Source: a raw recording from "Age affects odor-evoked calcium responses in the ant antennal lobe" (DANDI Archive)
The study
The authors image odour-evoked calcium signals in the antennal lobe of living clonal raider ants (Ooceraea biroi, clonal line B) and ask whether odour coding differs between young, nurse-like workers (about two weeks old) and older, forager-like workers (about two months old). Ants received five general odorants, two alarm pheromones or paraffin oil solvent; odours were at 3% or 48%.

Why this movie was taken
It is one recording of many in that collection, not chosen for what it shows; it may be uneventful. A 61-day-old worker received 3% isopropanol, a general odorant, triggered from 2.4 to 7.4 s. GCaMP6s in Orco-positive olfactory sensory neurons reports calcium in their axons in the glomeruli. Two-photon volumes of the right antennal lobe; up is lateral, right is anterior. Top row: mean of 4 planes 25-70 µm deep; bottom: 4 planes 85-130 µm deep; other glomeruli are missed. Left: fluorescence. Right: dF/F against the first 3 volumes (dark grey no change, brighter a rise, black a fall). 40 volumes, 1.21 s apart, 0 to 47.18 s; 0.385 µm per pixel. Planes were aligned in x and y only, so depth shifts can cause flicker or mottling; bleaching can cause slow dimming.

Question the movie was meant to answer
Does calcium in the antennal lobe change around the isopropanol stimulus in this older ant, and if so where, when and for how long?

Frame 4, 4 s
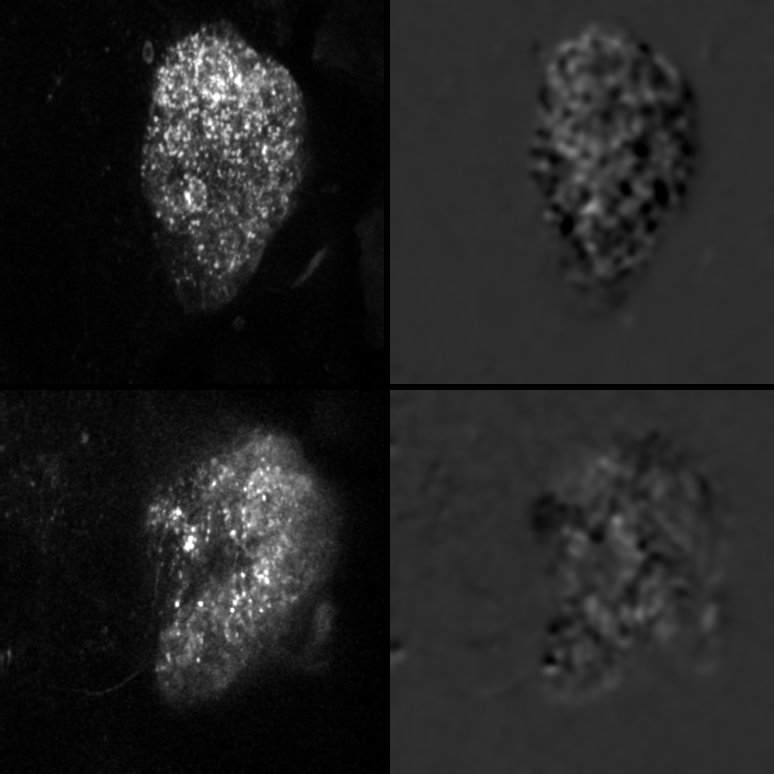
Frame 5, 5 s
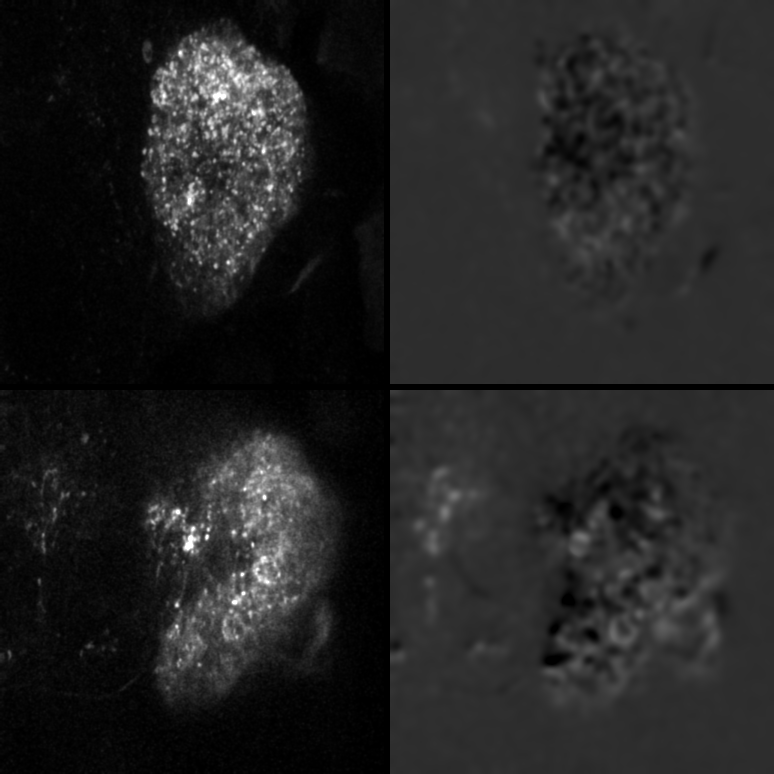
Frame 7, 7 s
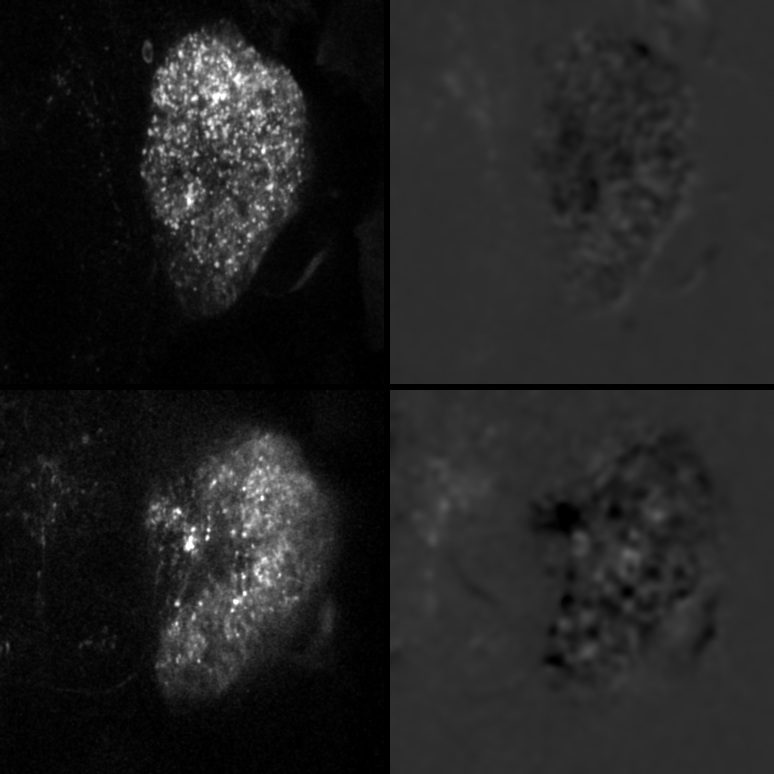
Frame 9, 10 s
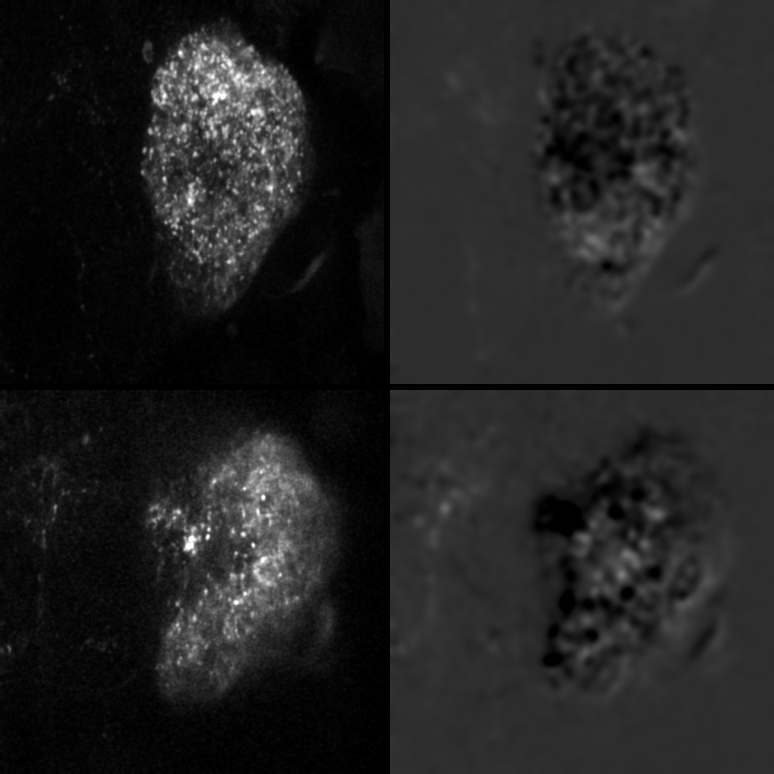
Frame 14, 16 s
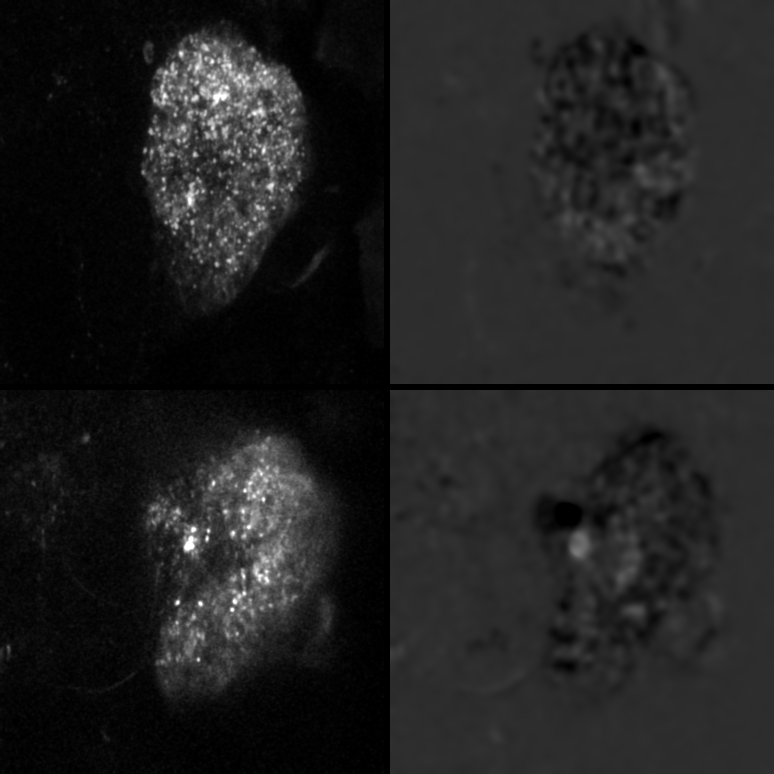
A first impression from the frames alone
Stimulus-timed calcium signal in beaded fibres outside the antennal lobe. The frames show a branched, beaded set of strands brightening together at 5 s, during isopropanol, then fading over several volumes with the same layout and nearly gone at 12-13 s. Later jolts of the lobe do not revive them, including partial returns to its 10-16 s arrangement. The notes measured about 85% at the deep peak and report the same fibres brightening at 4-5 s in another isopropanol and an ethanol recording from this ant. The background predicts signal in lobe glomeruli, not outside them. By inference, these could be Orco-positive axons ending outside the lobe, neurons expressing the sensor ectopically, or modulatory or mechanosensory fibres driven by air or by the ant's own movement. The cell type is unknown.

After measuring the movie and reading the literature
Stimulus-timed signal in fibres outside antennal lobe
In one old ant, beaded fibres lying behind the brain's smell centre brightened within seconds of the odour trigger in all three trials we could open, but three other ants showed no clear match and no odour-free control was available.

In 3 of 3 trials of one old ant, beaded fibres outside the antennal lobe brightened just after the odour trigger; 0 of 3 other ants showed a clear match. The tests that would settle trigger and cell type (solvent trials, 3D registration, a second channel, tracing) could not be run.

In the main movie a branched arbor posterior to the lobe brightens at 4.8 s, stays up for about six volumes and decays with a time constant near 7 s. With a mask drawn from a different movie, it goes from 24 to 76 raw units between consecutive volumes. It later sinks to 9.5, below its starting level, which is unexplained. The lobe-wide mean hardly moves, though one lobe site rises slowly.

Could projection, averaging or excerpting produce it? Each panel averages four planes aligned only in x and y, so a depth shift could swap structures in. One nearby bead does vanish at frames 3-5, so tissue moved. But the fibres are bright with that bead dark and with it bright, are dark before and long after the odour at matched lobe patterns (r 0.84-0.90), and keep their rise after lobe pattern is regressed out. The rise appears in both plane sets. Depth is therefore unlikely, not excluded. The whole recording was used, so excerpting is not a factor.

The same arbor responds in the second isopropanol trial and, one volume earlier, in the ethanol trial. Ethanol is the weakest case: its onset coincides with its largest jolt and it has no well-matched earlier frame. In two of three other ants a weak local statistic exceeds its own later range, at about a tenth of the size; this could be small responses or lobe scatter.

Identity is inference. The paper treats expression as specific to sensory neurons and measures only the lobe. In Anopheles, Orco-positive axons do reach a region outside the lobe; in Aedes, orco-QF2 drivers with a marker cassette gave spurious central-brain label. Shape and similar response to two odours lean me slightly towards off-target central neurons, but a shared transgene should then recur in other ants. Trigger is also open: airflow is held constant by design, yet valve, touch or arousal could act.

What remains new against the nearest opened paper (PMC11265976) is the activity itself, outside the lobe, in this one ant. The earlier line paper was closed and no figure was visible, so the fibres' anatomy may already be published.

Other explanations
1. Genuine Orco-positive sensory axons leaving or bypassing the lobe, about 30%. For: driver design; mosquito Orco-positive labellar axons reach the SEZ. Against: posterior branched arbor, no traced link to a nerve, similar response to two odours. The smooth fibres leaving the lobe do not respond.
2. Valve, air or the ant's own movement as trigger rather than odour, about 40%; overlaps the identities above. For: same response to ethanol and isopropanol; lobe shifts near onset in the main movie (frames 3-5) and ethanol (frames 2-4). Against: isopropanol 626 has no large jolt at onset; the ethanol lobe is already displaced at frames 2-3 with fibres dark; later jolts give nothing. Air flow is held constant by design, and ants were pre-screened with paraffin oil for constant baseline fluorescence, which was not reported for these fibres.
3. Depth or focus change, about 5%. For: one nearby bead vanishes at frames 3-5, and ethanol onset coincides with a jolt. Against: bright and dark fibre states occur at matched lobe pattern and in both states of that bead; the rise lasts many volumes and appears in both plane sets.
4. Scattered lobe light, about 1%: lobe mean flat, rise in sharp beads.
5. Autofluorescence or pH change, about 4%: no second channel.

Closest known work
Nearest opened: PMC11265976: same data and line, lobe and glomerular responses only, with a strong decline of lobe isopropanol responses in old ants at 48%. New relative to it: the extra-lobe response in one ant.
PMC5063964 (opened, passages): Orco-positive neurons innervate a region outside the lobe (SEZ) in Anopheles; labellar origin, anatomy, no calcium response in the passages read. So Orco-positive axons outside the lobe are not new in insects.
PMC11917485 (opened, passages): Aedes orco-QF2 with 3xP3 marker shows spurious central-brain reporter; removing the marker cures it, leaving SEZ axons. So off-target label is not new either.
PMC5660842 (opened, passages): honeybee varicose tyramine fibres in the protocerebrum; morphological parallel, no activity.
PMC8691435 (abstract only): air pulses activate honeybee antennal-lobe glomeruli.
PMC13733831 (abstract and passages only): spontaneous OSN activity in raider ant pupae.

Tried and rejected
Depth matching, lobe-component regression and jolt correlation were tried as artefact explanations and did not account for the rise; they use the lobe as proxy, and the regression extrapolates from frames outside 4-18. A check failed on a formatting error and was rerun as a check. In a check structures were selected on frames 5, 7 and 9, so peaks there in other ants are selection bias; held-out frames 6 and 8 show about 2-5 raw units against roughly 27-68 in this ant. Three blocks labelled 'lobe' at x 51-58 in a check are the fibres, caught by a loose mask; the one true lobe site listed, (238,165), rises slowly to about +60% at 10-12 s, so the lobe is not silent. Ten searches returned no report of this response.

